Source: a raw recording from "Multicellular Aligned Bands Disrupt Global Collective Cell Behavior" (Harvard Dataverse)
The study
The authors confine primary pig aortic valve interstitial cells to circular collagen islands, nominally 400 µm across, microcontact-printed on polyacrylamide gels of about 20 kPa, and study collective cell behaviour. The collection also holds untreated islands imaged about daily and islands depleted of calcium with EDTA; these are separate experiments.

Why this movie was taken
It is one of several 24 h time-lapses of single untreated islands, not chosen for what it shows. Cell type is inferred from the paper, as the files are unlabelled. Grey is phase contrast. Red is the authors' overlay, inferred to be propidium iodide (dead-cell nuclei), said to be applied at the start; its brightness is uncalibrated, so fading does not mean recovery or clearance. 50 frames, inferred 30 min apart (about 24.5 h); scale about 1 µm per pixel, inferred from island size. No clock or scale bar; culture age at the start is unknown; no stimulus is recorded. The crop follows the island; black margins lie outside the camera field and may hide part of it. Abrupt whole-frame changes in focus or shading are artefacts. Grey was divided by each frame's median.

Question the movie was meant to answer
How do cells on a confined circular island arrange themselves and move over about a day, and where and when does red-marked death appear, if at all?

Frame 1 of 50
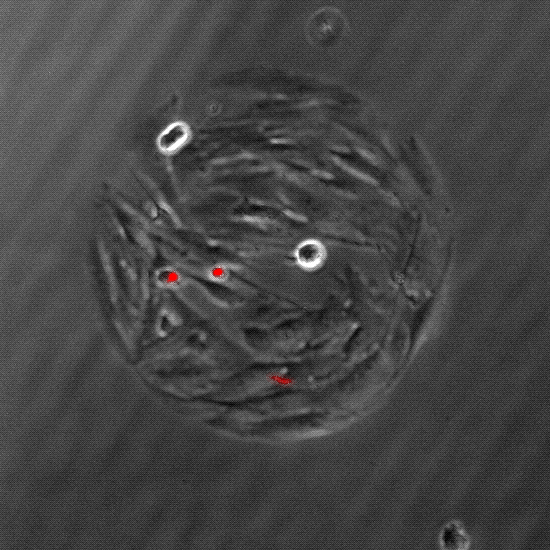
Valve interstitial cells are the fibroblast-like cells that maintain the aortic valve's matrix. They grip collagen through integrin adhesions, pull on it with actomyosin, and on stiff substrates often become contractile myofibroblasts. Here the printed collagen sets where they can attach, so a crowded sheet pulls against a compliant gel and against itself. In other confined spindle-cell layers, cells align with neighbours and with the boundary; because a circle cannot satisfy both everywhere, misaligned spots (defects) must form. The movie asks how this arrangement evolves and where cells die.

The island is already nearly confluent and patterned. Elongated cells follow the rim, most clearly along the lower and left margins, while interior cells run in oblique streams across it. On the left, steep rim cells meet an oblique stream, so orientation changes abruptly there. The upper-left margin looks less completely covered.

Some death precedes filming: two compact nuclei in the left interior carry presumed propidium iodide, implying lost membrane integrity, and a fainter, elongated mark lies in the lower layer. Two bright, rounded, unmarked cells, one near the centre and one at the upper-left edge, could be dividing, poorly attached or early in dying. One frame cannot show motion or link death to misalignment.

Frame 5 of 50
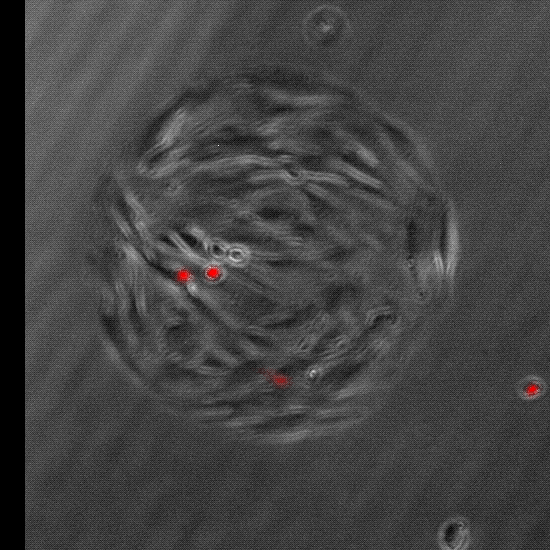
The island is still gaining cells while it rearranges. Within 30 min the central rounded cell pinches in two, and by an hour its daughters elongate end to end along the surrounding stream. This settles the earlier question: it was dividing, not dying. The rounded cell at the upper-left edge flattens without taking up dye, and elongated cells then line that thinly covered margin; it too may have been finishing division. Later another cell rounds up beside the dead nuclei and is replaced by two small rounded bodies, probably a third division. Rounding for mitosis briefly loosens a cell's grip, and respreading restores it, perhaps guided by neighbours and the rim.

The two dead nuclei draw closer, from about 46 to 29 µm apart, probably carried by living cells around them. I see no clear new death inside the island; the marked body beyond the right margin appears abruptly, so it probably drifted in.

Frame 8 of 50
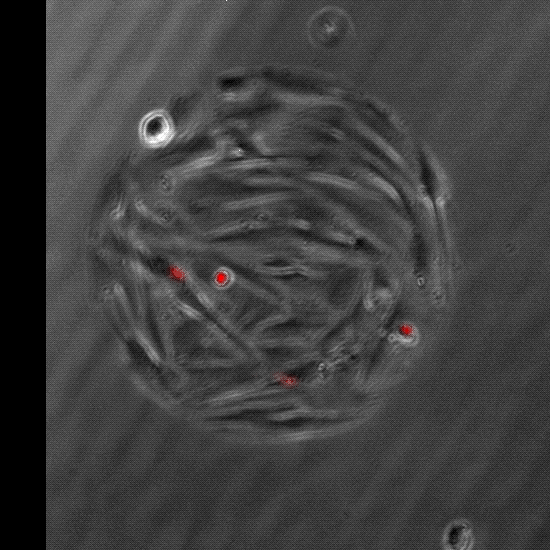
The layer keeps shifting without clear net growth in its stained dead population. The small rounded pair beside the dead nuclei disappears within about 30 min, leaving elongated cells there and no new dye, which favours respreading daughters and supports the third division. The two dead nuclei then separate from roughly 30 to 45 µm, almost wholly undoing their earlier approach, so living cells probably jostle them back and forth rather than draw them together.

At the upper-left rim, a long cell lies along the boundary, then within one interval a large, bright, unmarked rounded cell appears there and the rim is less evenly covered. It probably let go for mitosis, though detachment or a settled floating cell remains possible.

The dead body seen outside is probably the one that lodges at the lower-right rim within 30 min, an arrival rather than a local death. Upper cells form long arcs that bend along the right boundary, while the left-side mismatch persists.

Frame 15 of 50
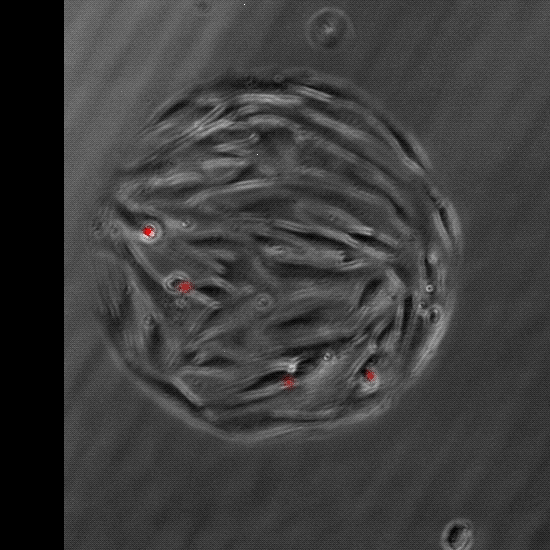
A burst of division and local flow reshape the layer without visible new death: the same four dye-marked bodies remain throughout. The rounded upper-left cell puts out processes within 30 min and lies flat along the rim by an hour, ruling out lasting detachment, though I cannot resolve two daughters. A rounded cell at the upper-right rim also flattens without a visible doublet. Five other cells then form bright doublets between 2 and 2.5 h: two in the upper left, followed by central, right-rim and lower-right ones. These are probable divisions, and nearly all flatten or lose their rounding within 30 min without taking up dye.

The compact dead cell crosses above its fainter neighbour and travels roughly 85 µm toward the left rim, mostly within one hour, then slows. The lower-right one moves nearly 60 µm down the rim and inward. Both paths run clockwise, but the other two marks barely move and the layer as a whole does not turn clockwise, so this is local carriage. Probably the refractile bodies ride loosely on moving cells.

Streams now converge near the left and right margins, perhaps two opposing defects.

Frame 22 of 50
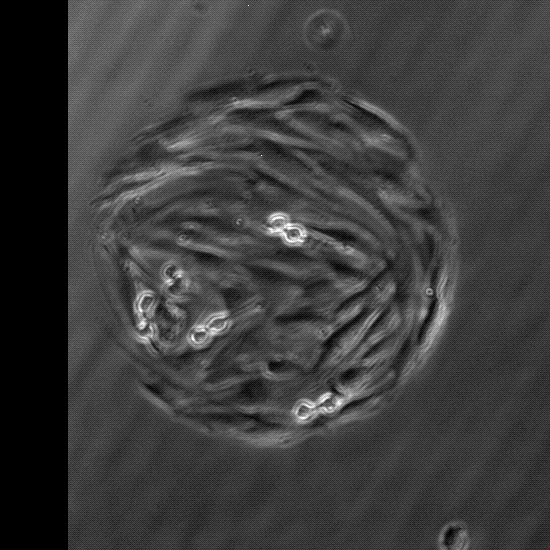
Cell division continues, with four unmarked refractile doublets present at once, in the upper interior, left interior, left rim and lower margin. Half an hour earlier, thick spindle-shaped cells occupy most of these sites, so entry into mitosis and cytokinesis probably fit within one interval. Each doublet lies roughly along the local stream or rim. In other animal cells the spindle follows the parent's interphase long axis (PMC7521479), so division here can probably preserve local alignment. The cluster may be partial synchrony or chance. Earlier, a cell beside the lower dead body also rounds up, probably divides, and flattens.

The compact dead cell reverses, coming back from the left rim to settle against its fainter neighbour. The lower body, previously still, shifts about 40 µm toward the right over 2.5 h. The layer as a whole turns only about 5° counterclockwise, so these are mainly local rides. Dye signal fades from all four marks and is gone by the end, yet the left pair's refractile bodies remain. Sister islands lose their signal at the same time, so this reports the imaging, not clearance or recovery. Unstained new deaths can no longer be excluded, including in the ragged patch beside that pair. Both convergence zones persist.

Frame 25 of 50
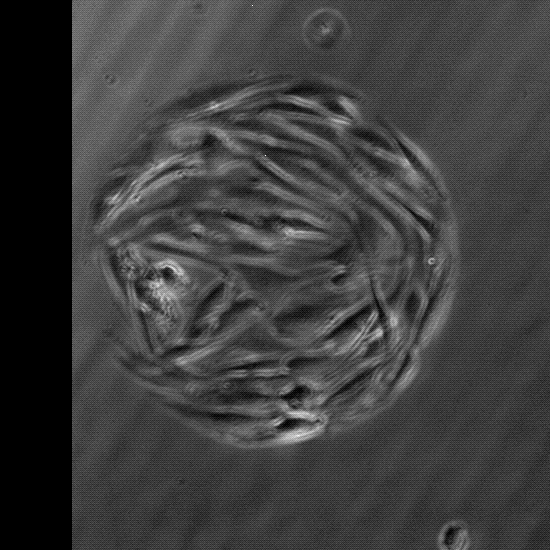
The daughters respread quickly, returning newly divided cells to the layer. Within 30 min all four bright doublets lose their rounding; the upper-interior pair is clearest, stretching end to end along its stream and then becoming hard to tell from its neighbours. This supports division preserving local alignment, presumably as new adhesions form in a space already bounded by aligned cells.

The right convergence changes too. The upper stream met the lower oblique cells at a sharp apex; steep cells now link them, so the layer turns in a smoother bend. Neighbours probably reoriented rather than the misalignment vanishing.

On the left, the ragged patch beside the dead pair becomes brighter and coarsely granular over the last hour, inside a wedge between rim cells and two streams. Living cells ruffling or piling around debris, or a cell breaking down, could each explain it; with the dye signal gone, its absence cannot decide. Cells at the lower margin also thicken, perhaps contracting or nearing mitosis, but none has rounded up.

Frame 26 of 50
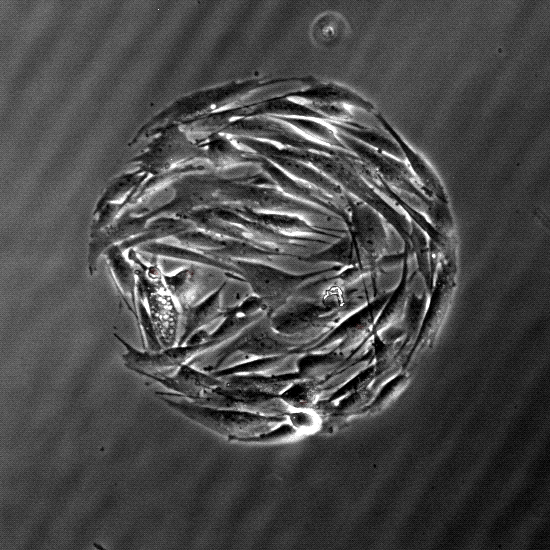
The granular patch in the left wedge now resolves as an elongated cell packed with bright, vesicle-like bodies, squeezed between steep rim cells and the oblique stream. A sharp return to focus makes it readable, so the vesicles need not be new. They could be vacuoles in a stressed or dying cell, or debris taken up from the dead body touching its upper end; fibroblasts are known to engulf dead cells (PMC5712531). Its own body carries no clear dye, so membrane rupture is not shown. Near the centre a small, crinkled, refractile body, also without clear dye, comes into view; it could be debris or a dying cell.

Faint dye returns at four places, the same number as before: the left pair, the lower layer and the lower-right interior. Sister islands regain signal at the same moment, so an imaging change probably restores it. The two lower marks lie tens of µm from where they were last seen and cannot be told apart, but I see no additional site of death.

At the lower margin, one of the thickened cells now looks rounded with a bright halo, probably entering mitosis. Long, thin cells cross others near the right bend, suggesting the layer overlaps there, while the left edge remains drawn inward beside the wedge.

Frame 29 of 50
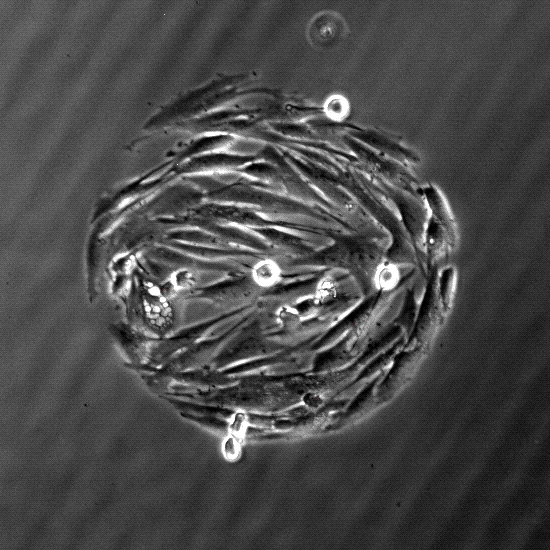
Cells are rounding up faster and in more places than in the preceding hours, while the rim loosens. An upper-interior cell rounds first. Half an hour later it is flattening, another is thickening at the rim above it, and cells have also rounded at the left rim, the centre, the lower margin and the lower right. The central one becomes two irregular bodies along its stream, probably daughters, lying beside the older crinkled body, which is not one of them. Two more spheres, one near the centre and one at the right convergence, follow. Most are probably mitotic, though detachment or early death remains possible for some.

The lower-margin doublet now points outward across the rim, so division does not always preserve alignment. The upper-left edge draws in by about 20 µm and the top by about 15 µm. A rounded cell also perches on the upper-right edge, where rim cells separate and gaps open, perhaps because rounded cells release their grip while neighbours keep pulling.

The long cells crossing the right bend withdraw, so that overlap was brief. In the left wedge, the vesicle-filled cell shortens and its vesicles become fewer and larger, as if merging; progressive vacuolation or maturing engulfed debris would both fit. No new dye-marked site appears.

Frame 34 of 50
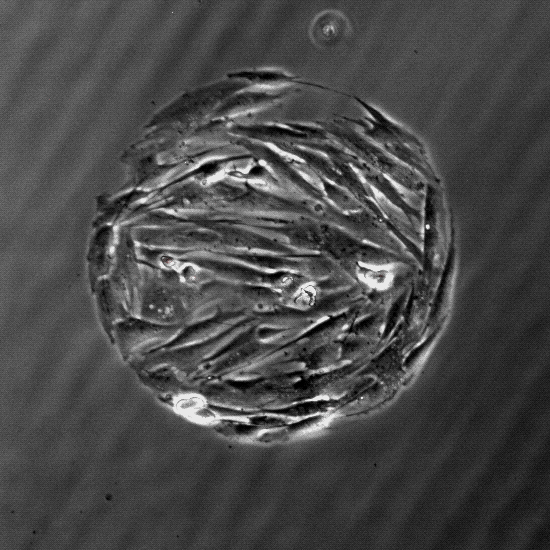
Division continues as the layer both heals and tears at its edge. In the upper interior a cell rounds, becomes an elongated pair within 30 min and starts flattening; a central pair does likewise. The outward-pointing lower doublet is drawn inside the rim. A doublet lying along the rim then appears about 40 µm away, either a second division or the same pair still rounded, so the boundary seems to restore alignment. The crinkled central body stays round and unspread throughout, so it is probably dying or detached.

New rounding recurs at the right convergence, and here the lower-right dye mark travels about 55 µm and ends inside the rounded cell's outline. It is therefore an old dead body, probably stuck to or engulfed by a living cell, rather than a new death.

The rounded upper-right cell flattens, and elongated cells cover that margin by an hour. Then a gap opens beneath them, and rim cells end up joined by one thin strand arched over bare substrate. Probably the inner layer contracts while the rim cells keep their grip. The drawn-in left edge, by contrast, fills with cells.

In the left wedge the vesicles dwindle over about 1.5 h, leaving a flat, spread cell without dye. Focus holds meanwhile, so this is a real loss that favours recovery or digestion over progressive vacuolation, though bursting remains possible.

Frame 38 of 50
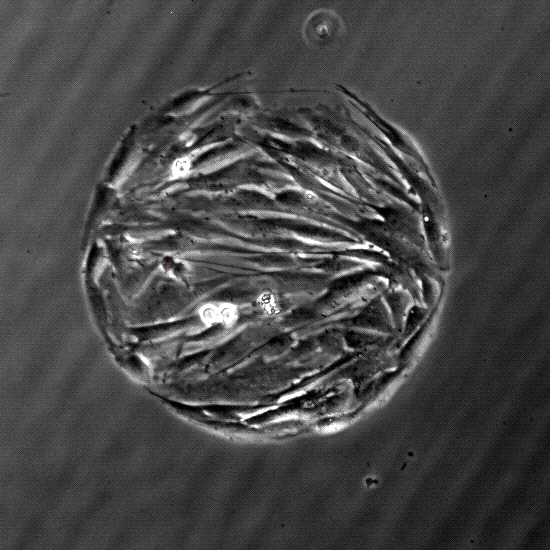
The upper rim is being reorganised under tension. The strand that arched over the gap straightens into a taut chord, the cell cap anchoring its left end is drawn away from the top, and rim cells on either side end in bare tips. Inner cells spread up to close much of the gap, so only the outermost crown is left empty. The upper-left margin, previously drawn in, is relined by elongated cells.

Division continues. The lower-margin doublet flattens along the rim within an hour, supporting realignment there. A thickened spindle in the lower interior becomes a doublet within 30 min, roughly along its stream. Other cells round in the lower-right and upper-left interior; the lower-right one loses its rounding within an hour, but I resolve no daughters.

The crinkled central body never respreads, then shifts about 50 µm in one interval, favouring a dying or detached passenger. At the right convergence, the rounded cell flattens and the faint dye mark stays in the dark, spread area it leaves. Because that mark was carried in with the cell, it is not evidence of a new death, and division of the cell remains possible though daughters are not clear.

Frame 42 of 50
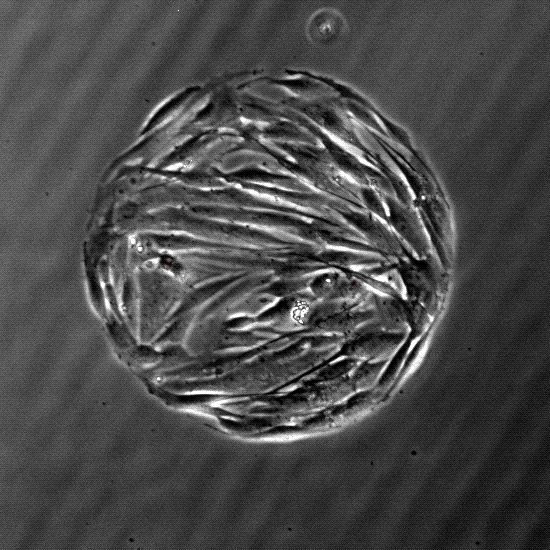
The upper rim heals. The taut strand persists for 30 min, then is gone as the left cell cap curls back at its tip; by 1.5 h cells fill the crown, and by 2 h elongated cells line nearly all of it. The strand probably broke or let go, and inner cells spread onto the exposed collagen, guided by its edge.

Division continues. The central doublet flattens within 30 min, yet another forms there an hour later, too soon for its daughters to divide again, so a neighbour probably did. A left-rim cell rounds, elongates along the boundary and flattens, again preserving rim alignment. The crinkled body shifts about 30 µm farther left, then about 60 µm back over 1.5 h, without clear dye, so it is probably a detached or dying passenger.

At the right convergence, streams tighten into a dense node nearer the rim, with long cells crossing it. The faint dye mark stays behind in the interior, and I see no new one.

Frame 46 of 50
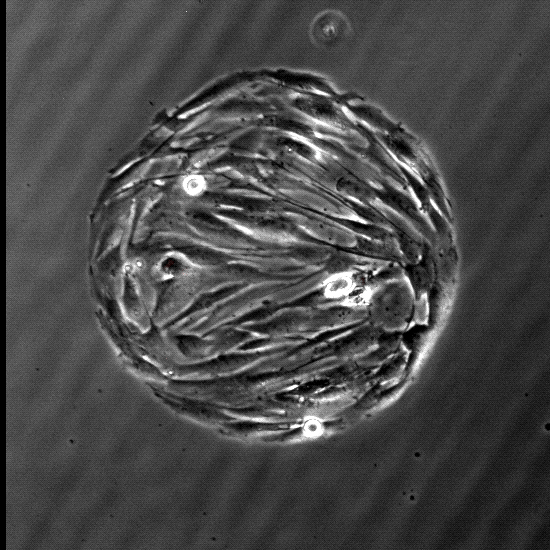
The layer keeps dividing as the tense right-hand node opens into a looser arrangement. Two cells round up in the lower interior and at the lower-right rim, form doublets within 30 min, and flatten by the next interval. The rim doublet follows the boundary, but the interior one lies across its stream; within another 30 min elongated cells there run with the stream, suggesting that neighbours realign daughters even after a misaligned division. New spheres in the upper-left interior and at the lower margin are probably entering mitosis.

At the node, the long crossing cell thins to a thread, then is gone. A thick bright cell near its inner end becomes rounded and elongated, perhaps that same cell letting go to divide. The node splits into two anchor points joined by a thin arc, exposing a broad, flat cell.

The crinkled body travels about 60 µm here and breaks up, supporting a dying passenger. It now lies against the faint dye mark, which was there before it arrived, so their proximity is not evidence of a new death.

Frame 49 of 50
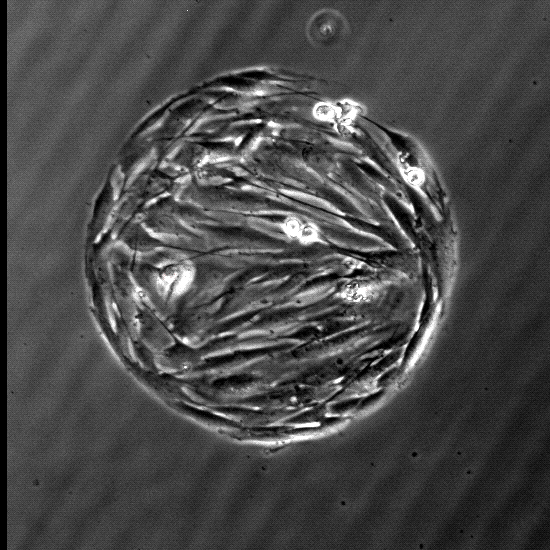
The upper-right rim loses its grip again while division continues elsewhere. A boundary cell there retracts into a dark wedge, the edge is drawn inward, and by the end a thin strand links rounded cells to the neighbouring rim, much like the earlier tear. Two cells round up along this stretch. The lower one forms a doublet within 30 min, probably dividing, but then only one round body and small fragments are obvious; the upper becomes a lobed cluster, so division, blebbing and early death all remain possible. Neither shows clear dye.

The upper-left and lower-margin spheres form doublets within 30 min and flatten by the next interval, supporting mitosis. A new central doublet follows its stream. The cell beside the right node flattens without a visible doublet, so its suggested division is unconfirmed.

In the left wedge, material around the dead pair thickens into a bright dome about 40 µm across, and the pair's two marks come together within it. A living neighbour may be contracting, rounding or wrapping the debris; one view from above cannot say.

The node's thin arc becomes a smoother rim band, though streams still converge there. The fragmented passenger stays put.

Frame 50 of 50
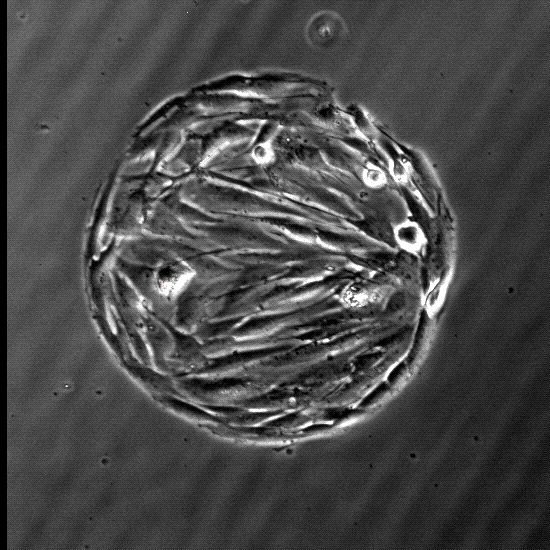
The upper-right rim recovers part of its grip as the rounded cells there flatten. The lobed cluster and connecting strand give way within 30 min to elongated cells along the edge, although a notch remains. Respreading without clear dye favours division over death, but loss of some cells cannot be excluded. The lower body becomes a spindle beside a sphere farther inside, which may be its displaced sister or a new rounding.

The central doublet flattens into its stream, supporting division. Another cell rounds in the upper interior, and a large one beside the right node, probably both entering mitosis; a node rim cell thickens too.

Faint dye persists in the left dead pair's dome, and traces remain in the lower layer and beside the fragmented passenger; no clear new death appears. Over the day, then, division and local tearing and healing remodel the layer while the left and right convergences endure. Marked death is sparse and accounted for by bodies present at the start or carried in, so a link to these defects remains unproven, and unstained deaths remain possible.

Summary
Valve interstitial cells grip the printed collagen, probably through integrins, and pull on it and each other with actomyosin. Because a circle cannot keep every cell parallel to both rim and neighbours, their streams must bend or meet at defects; spindle cells on small discs typically hold two (PMC8767198). The nearly confluent layer begins with rim-following cells and an abrupt orientation change on the left. By 7 h streams clearly converge near opposite left and right margins, with a three-way wedge forming on the left, and at 24.5 h arcs still run between the two sites, though individual cells and the right node keep rearranging. Cells round, form doublets and usually flatten within 30–60 min throughout, with bursts near 6, 10.5 and 14 h, so division repeatedly remodels the layer. The upper rim loosens around 14 h, tears by 16.5 h, hangs on a taut strand at 18.5 h and is largely relined by 20.5 h. The upper-right rim pulls inward again at 24 h and partly recovers. Dye-marked bodies are few and are carried locally; the layer as a whole turns less than 10° over the day.

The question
The movie answers the question in good part. Arrangement is clear: cells follow the rim and form interior streams converging on the left and right (frames 15, 42 and 50). Movement is local sliding, division and edge retraction, with only a slow counterclockwise drift of about 6° (frames 12–25) and no sustained rotation. Marked death is sparse. Three marked bodies are present in frame 1; a fourth, outside in frame 5, probably arrives at the lower-right rim by frame 6. Four sites are again seen when signal returns at frame 26. The mark near the right convergence is followed continuously from there, carried in with a living cell (frames 29–34), so no new marked death is seen. The loss and return of dye (frames 21–26) occurs in sister islands too and reports the imaging; that gap, the weak later signal and unstained deaths, such as the crinkled central passenger (frames 26–50), still limit the count. Dead bodies end near both convergences, but they predate the movie or were carried there, so one island cannot link death to defects.

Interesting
1. Division may preserve alignment. Most doublets follow their stream or the rim, as expected if spindles follow the parent's long axis (PMC7521479), and after misaligned ones (frames 29–34 and 44–46) cells there soon lie along the local direction. Neighbours may guide respreading. Moderately sure; nuclear and spindle labels with tracked daughters, with and without mitotic arrest, would test it.

2. Rim tearing may begin where rounded cells loosen their grip. A rounded cell sits on the upper-right edge at frame 29, but it flattens and the rim is relined before the tear two hours later; rounding also accompanies retraction at frames 47–49. Healing is clear; the cause is uncertain, since tension could come first. Traction force microscopy, laser-cutting the strand and blocking division or myosin would separate these.

3. A vesicle-filled cell touches a dead body in the left wedge at frame 26. Its vesicles become fewer and larger by frame 30, then dwindle by frame 34 while focus holds, leaving a flat, unstained cell; later, material around the same dead pair thickens (frames 47–50). It could be digesting debris, as fibroblasts can (PMC5712531), or be stressed and recovering. The vesicle loss is fairly certain, its cause is not. Labelled debris, lysosome and macropinosome markers, and fresh viability dye would test it.

